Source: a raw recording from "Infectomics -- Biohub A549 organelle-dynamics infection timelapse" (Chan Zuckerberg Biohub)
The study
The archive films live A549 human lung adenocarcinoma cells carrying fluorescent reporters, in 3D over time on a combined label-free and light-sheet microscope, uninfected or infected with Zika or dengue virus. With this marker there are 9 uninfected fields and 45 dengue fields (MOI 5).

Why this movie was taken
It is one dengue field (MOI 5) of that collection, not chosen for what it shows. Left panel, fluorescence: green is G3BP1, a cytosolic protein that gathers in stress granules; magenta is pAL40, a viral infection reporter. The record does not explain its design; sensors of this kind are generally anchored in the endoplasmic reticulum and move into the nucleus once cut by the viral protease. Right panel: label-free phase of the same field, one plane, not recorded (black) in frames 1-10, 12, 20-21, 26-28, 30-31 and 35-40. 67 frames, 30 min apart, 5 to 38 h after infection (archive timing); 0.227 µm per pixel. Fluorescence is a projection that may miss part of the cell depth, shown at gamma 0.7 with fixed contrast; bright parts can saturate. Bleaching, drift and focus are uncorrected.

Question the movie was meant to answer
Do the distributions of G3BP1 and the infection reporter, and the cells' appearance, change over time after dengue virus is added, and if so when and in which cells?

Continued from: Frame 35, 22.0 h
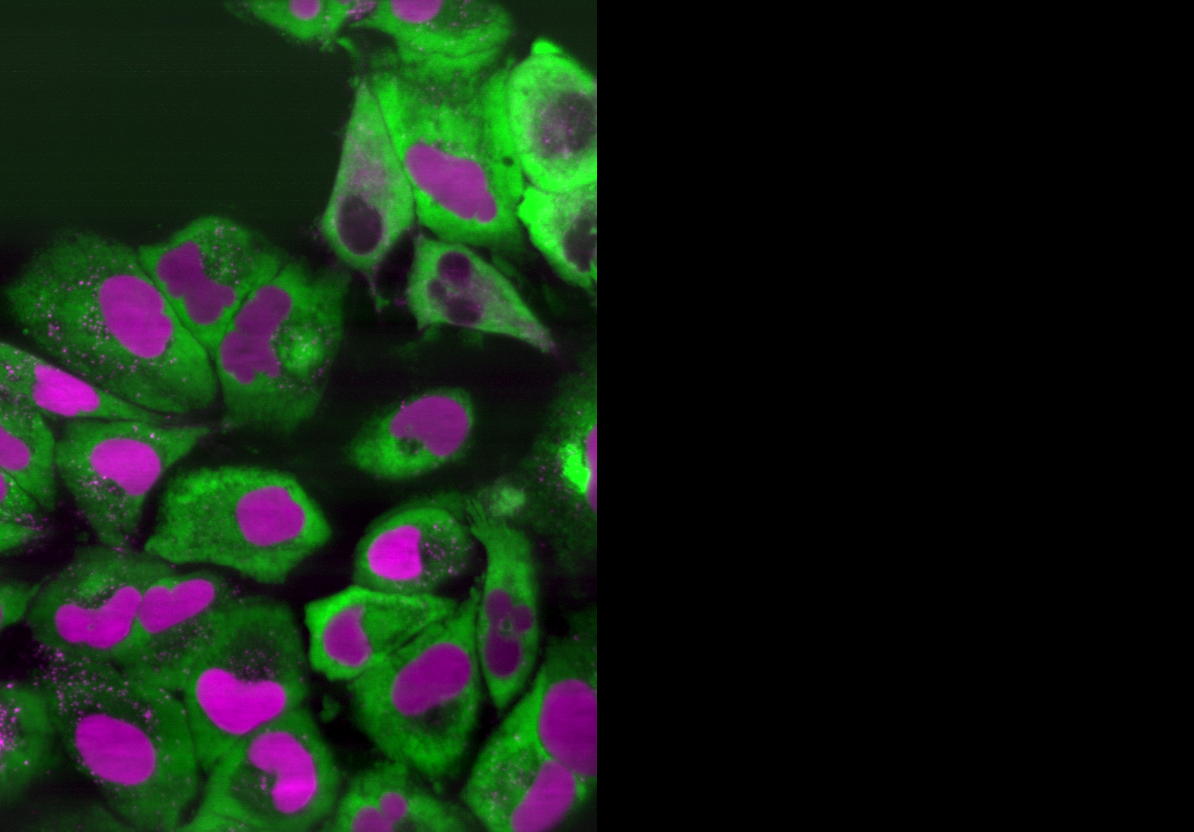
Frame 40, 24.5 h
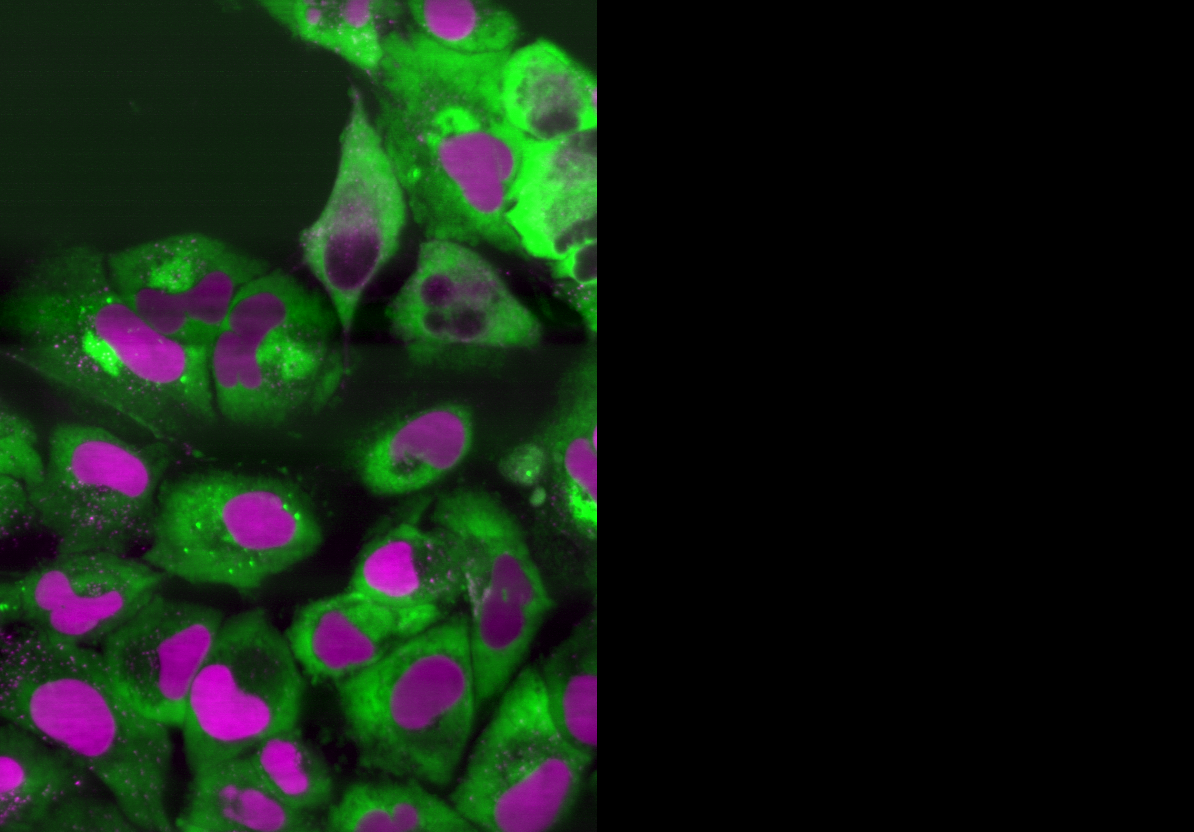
Stress granules now form in cells whose nuclei already hold pAL40, so protease-positive cells can still condense G3BP1, contrary to the early separation of the two states. The polygonal cell stays smooth through 23.5 h, shows many peripheral granules at 24 h, and keeps fewer at 24.5 h. The large upper-left cell forms granules from 23.5 h and also builds a bright G3BP1 mass against its nucleus.

Similar perinuclear patches appear in the neighboring lobed-nucleus cell and in a cell in the upper group. The first patch condenses by 23 h, then loosens, so I was too cautious in favoring crowding or thickness; G3BP1 is probably being recruited there. Dengue RNA binds G3BP1 in other work, so replication sites are possible but unproven.

Division continues: a pAL40-poor cell shows a metaphase-like plate at 22.5 h and yields daughters by 23 h. A pAL40-positive lower cell rounds at 23.5 h, divides by 24 h, and its daughters' nuclei refill with reporter.

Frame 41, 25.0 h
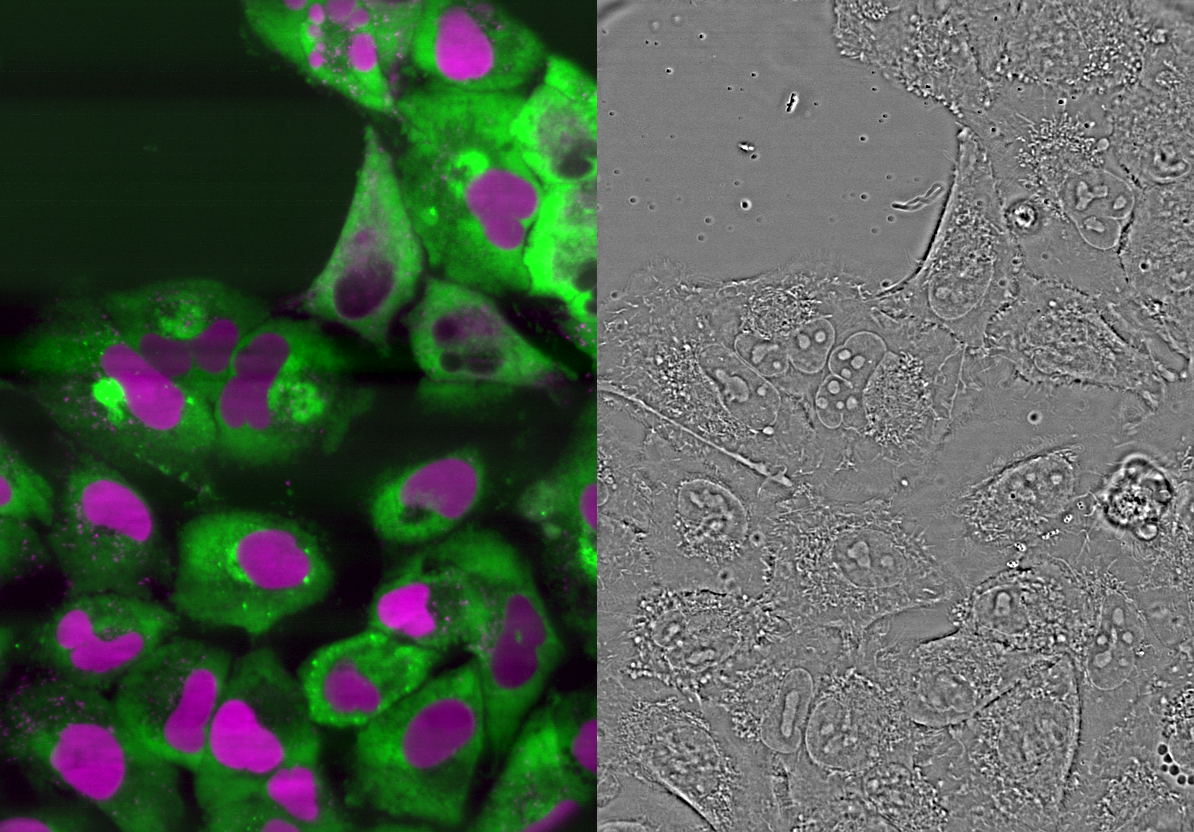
Stress granules appear in another protease-positive cell while the perinuclear G3BP1 masses tighten. In the lower group, a cell with moderate nuclear pAL40 had smooth G3BP1 at 24.5 h. It now carries many granules around its margin, probably because its translation is stalling. Its neighbors with similar or brighter nuclei stay smooth, so stress onset is not synchronized with reporter level.

The polygonal cell keeps only a few peripheral granules, but G3BP1 now gathers in a crescent against its nucleus. The large upper-left cell's mass rounds into a brighter, compact body, and the patch in the upper group also looks more compact. These could be condensates fusing or being collected toward the cell center, though one interval cannot show which.

In the lobed-nucleus cell the patch has dark holes, and phase shows densely packed vesicles there, so G3BP1 probably fills the spaces between organelles. Phase shows these cells still flat, with clear nucleoli, so condensation is not accompanied by collapse.

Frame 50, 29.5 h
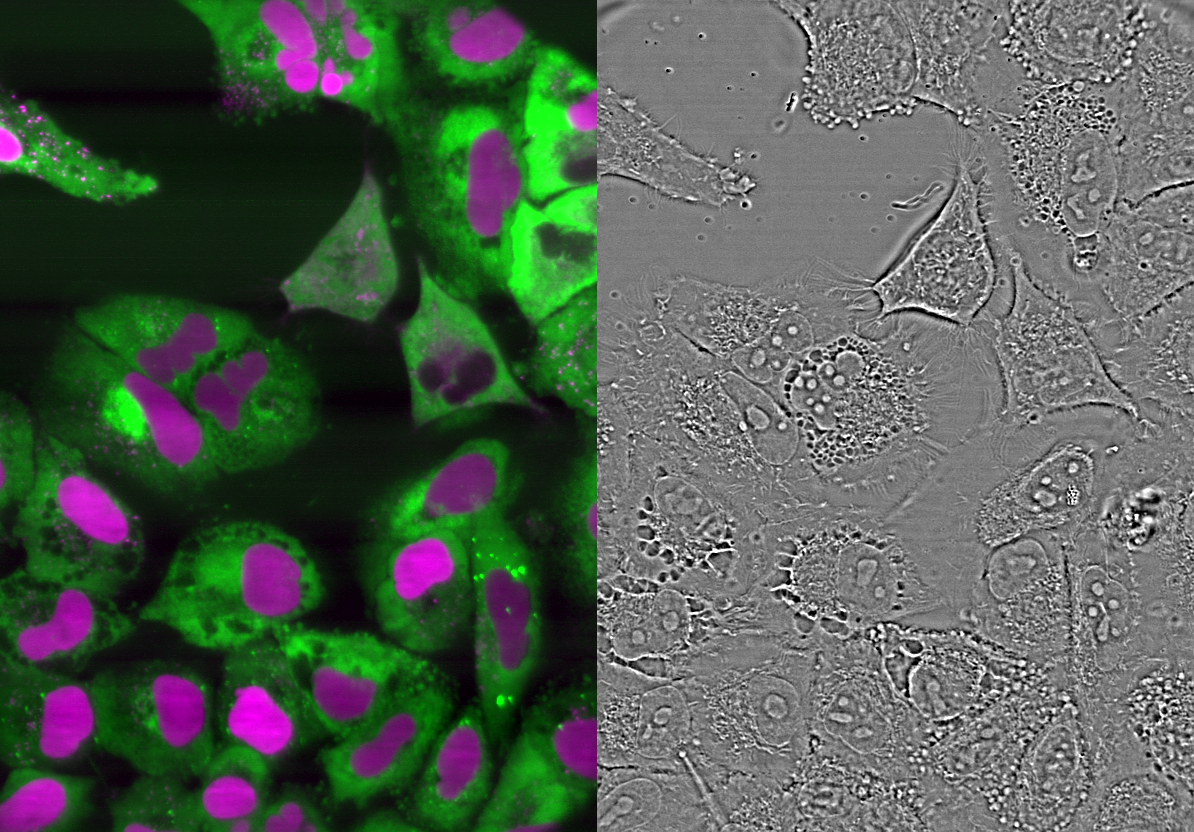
Vacuoles now swell through several protease-positive cells. A cell beside the dead remnant carries them from 26 to 28 h but has largely cleared them by 28.5 h, so vacuolation can be reversible. Lower-left cells are also vacuolated by 27.5-28 h. The lobed-nucleus cell follows by 28.5 h and the polygonal and upper-group cells by 29-29.5 h; in the polygonal cell the vacuoles exclude G3BP1. Swollen endosomes, macropinosomes or ER could produce them. Zika causes ER-derived vacuoles in other work [PMC6971992], but their origin here is unknown.

In those last three cells, the perinuclear G3BP1 masses brighten around 26-26.5 h and then disperse before or as vacuoles become prominent. They are therefore reversible too, except in the large upper-left cell. The lower-group granules gather near the nucleus and dissolve by 28 h. The elongated neighbor, which is the daughter that made the two early granule waves, starts a third at 25.5 h and keeps granules to 29.5 h, now with pAL40 in its nucleus. Its stress thus recurs both before and after detectable reporter entry.

Three lower pAL40-positive cells round up between 26.5 and 27.5 h, including that cell's sister, which shows a metaphase-like plate at 27.5 h. They bleb as they divide at 27-28 h, and spread daughters with refilled nuclei follow, so blebbing alone was weaker evidence of death than I implied. A triangular cell contracts at 29.5 h and loses its nuclear outline, possibly entering mitosis.

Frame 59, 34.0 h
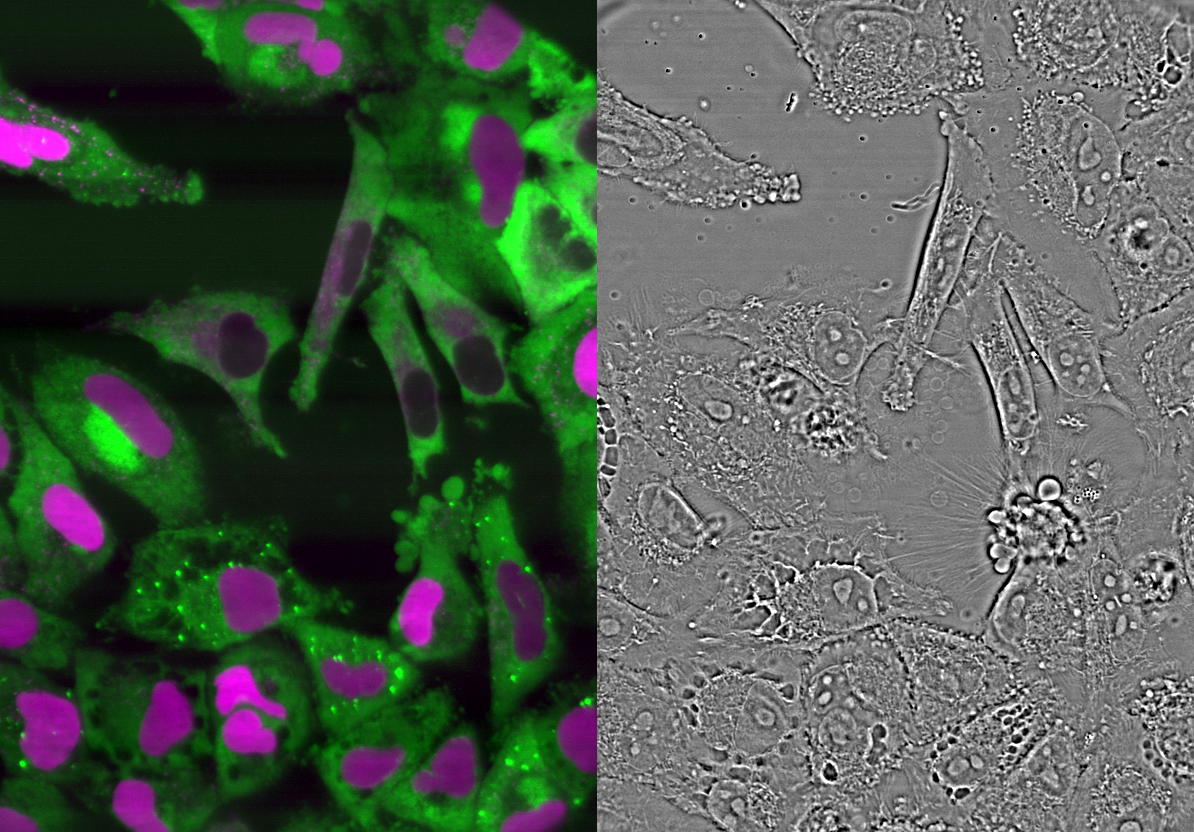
Two neighbouring protease-positive cells in the upper group die, while pAL40-poor cells keep dividing. The vacuolated lobed-nucleus cell rebuilds its perinuclear G3BP1 mass at 30-31 h; by 32 h it and its neighbor have shrunk, lost their distinct pAL40-filled nuclei and left crumpled remnants. Vacuoles and condensates precede this collapse, but do not predict it: the large cell beside them survives with its G3BP1 mass.

The polygonal cell's vacuoles swell and merge until 33 h, then largely shrink by 34 h as many G3BP1 granules appear. Membrane or ion stress may be stalling translation, though the link is a guess. A lower neighbor builds granules from about 31-32.5 h, and other lower cells carry them by 34 h, so stress is now more widespread.

The triangular cell did divide, by 30-31 h, and its pAL40-poor neighbor follows at 31-32 h; their daughters' nuclei stay dark. Near the old remnant, the positive cell that had cleared its vacuoles by 28.5 h stays spread through 33.5 h, then by 34 h is a body of large blebs on long retraction fibers, with no pAL40-filled nucleus left in view. Death is likely, though a single frame does not exclude mitosis.

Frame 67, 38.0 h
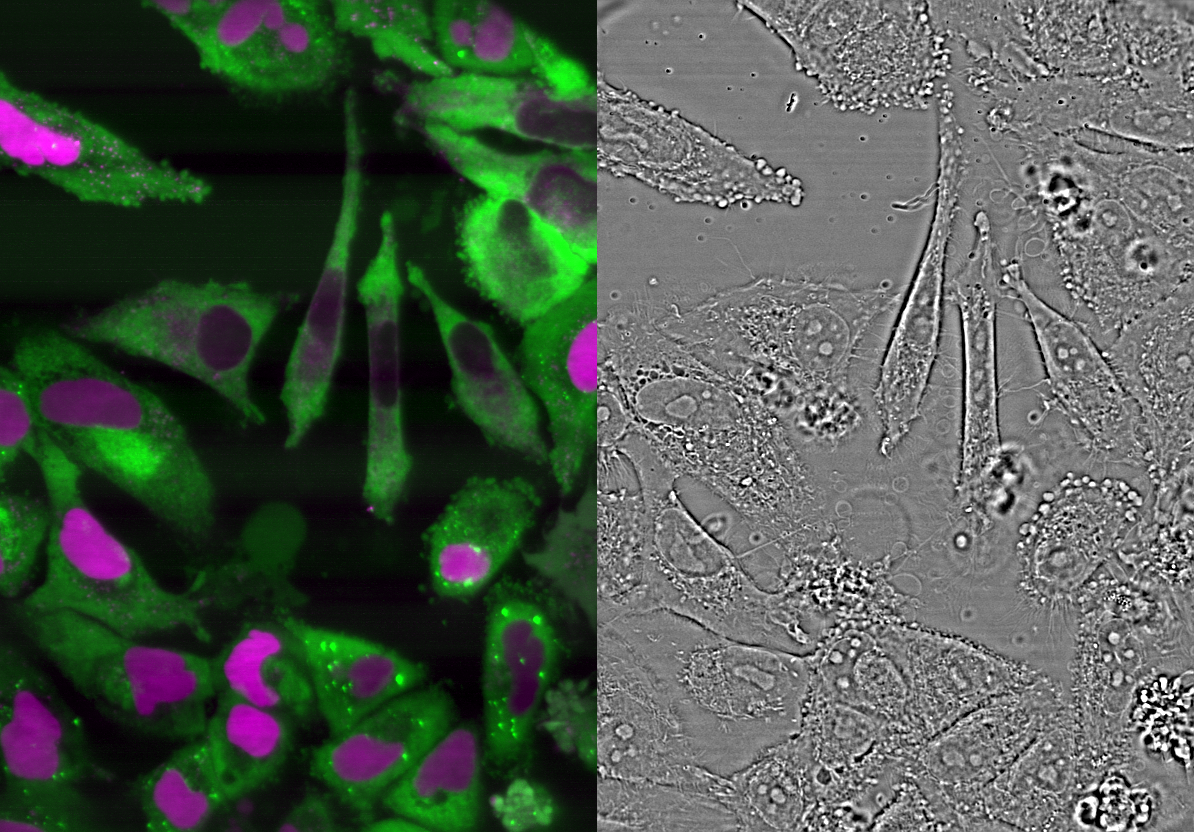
Death accelerates among protease-positive cells while the pAL40-poor cells persist. The cell that blebbed at 34 h, after clearing its vacuoles earlier, has died: only broken, fading blebs and a crumpled remnant lie there by 34.5-35 h, with no daughters. Toward the upper right, a large cell with bright G3BP1 masses flanking its nucleus stays spread through 35.5 h; by 36 h it blebs and its pAL40 nucleus crumples. The polygonal cell follows: still flat with G3BP1 granules at 36 h, it is a shrunken, blebbed body at 36.5 h and its reporter fades by 38 h, consistent with membrane failure. Blebbing bodies also appear at the lower right by 36.5 h. Onset is abrupt after hours of stress, resembling a threshold, though these reporters cannot identify the death pathway.

Granules do not guarantee prompt death: the lower elongated cell, which made the earliest granules, and its neighbors retain them, and the large left cell keeps its perinuclear mass. A bright-nucleus cell beside the 34 h remnant stays spread until its nucleus shrinks at 37.5-38 h, so it may be next. The spindle-shaped pAL40-poor cells keep migrating with smooth G3BP1, and their nuclei are as dim as those in uninfected fields, probably because they are uninfected or infected late.

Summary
G3BP1 reports stalled translation by condensing into stress granules. pAL40 probably reports dengue protease by entering the nucleus. At 5 h G3BP1 is smooth and nuclei are reporter-poor. Nuclear pAL40 rises in the first cells at about 6.5-7 h and fills many by 14 h; a late cell switches at about 15.5-17.5 h and divides by 21 h. Infected-looking cells still divide, and their daughters' nuclei regain reporter.

Early granules come and go in one daughter cell (8.5-12 h and 15-17.5 h) while its nucleus is pAL40-poor; that nucleus then fills gradually to 22 h, and granules return at 25.5 h. Perinuclear G3BP1 masses appear from 21 h and peripheral granules from 23.5-25 h in several pAL40-positive cells, often reversibly; granules are widespread among lower cells by 34 h. Vacuoles swell in some cells from 26 h. Death comes unevenly: one positive cell collapses at 19-20.5 h, two by 32 h, one at 34 h, and more at 36-38 h. A few pAL40-poor cells keep dividing and migrating to the end. In most cells protease activity precedes lasting translational stress by many hours, with death later and abrupt.

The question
Yes, for this field. All three readouts change. Nuclear pAL40 appears first, as the 5, 14 and 22 h frames show, in most but not all cells. Lasting, multicellular G3BP1 condensation follows from about 23.5 h, mainly in pAL40-positive cells but not in all of them; the 38 h frame shows peripheral granules and a perinuclear mass. Vacuolation and collapse are mostly late, although one collapse is under way at 19.5 h. The early granule cell shows that stress can precede detectable reporter entry.

Two uninfected fields support dengue as the cause of the main changes: over the same hours their typical nuclei stay no brighter than the cytosol, and they show no comparable spread of vacuoles or run of collapses. A dengue field from another well repeats nuclear filling by about 12 h, then vacuoles and deaths from about 25 h. The early granules in one cell are not tied to virus by this comparison, and there is no independent viral marker. Missing phase frames, depth shifts and mitotic re-import blur some onset times.

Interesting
1. One cell goes through three granule waves, the first about 1 h after its birth and more than 10 h before its nucleus clearly holds pAL40; its sister gains reporter sooner, without early granules. Viral RNA sensing ahead of protease, or stress unrelated to virus, could explain this. I am confident of the tracking, not the cause. Live double-stranded RNA sensing with phospho-eIF2α staining would test it.

2. A pAL40-poor group persists among positive neighbors. Two such cells divide at about 30-32 h, and four reporter-poor, mostly elongated cells remain at 38 h, probably their daughters. Their dim nuclei and diffuse cytosolic reporter match uninfected cells, so they may have escaped infection or resist it. Viral RNA and NS3 staining at the endpoint would tell.

3. G3BP1 forms perinuclear masses that differ from peripheral granules; some disperse, while the large left cell's persists. They could be replication-associated recruitment, gathered condensates or cytosol packed between organelles. Stress-granule proteins gather at Zika replication sites in other work [PMC6613768]. I am moderately sure that they are recruitment. Double-stranded RNA, NS3, TIA1 and organelle staining, with photobleaching, would separate these.

4. Vacuoles can shrink without immediate death, but may not spare the cell: one cell largely clears them by 28.5 h and dies at 34 h, and the polygonal cell loses most by 34 h as granules appear, then dies at about 36.5 h. Membrane stress might stall translation, but that is a guess from few cells. ER and endosome markers and vacuolation inhibitors would test it.

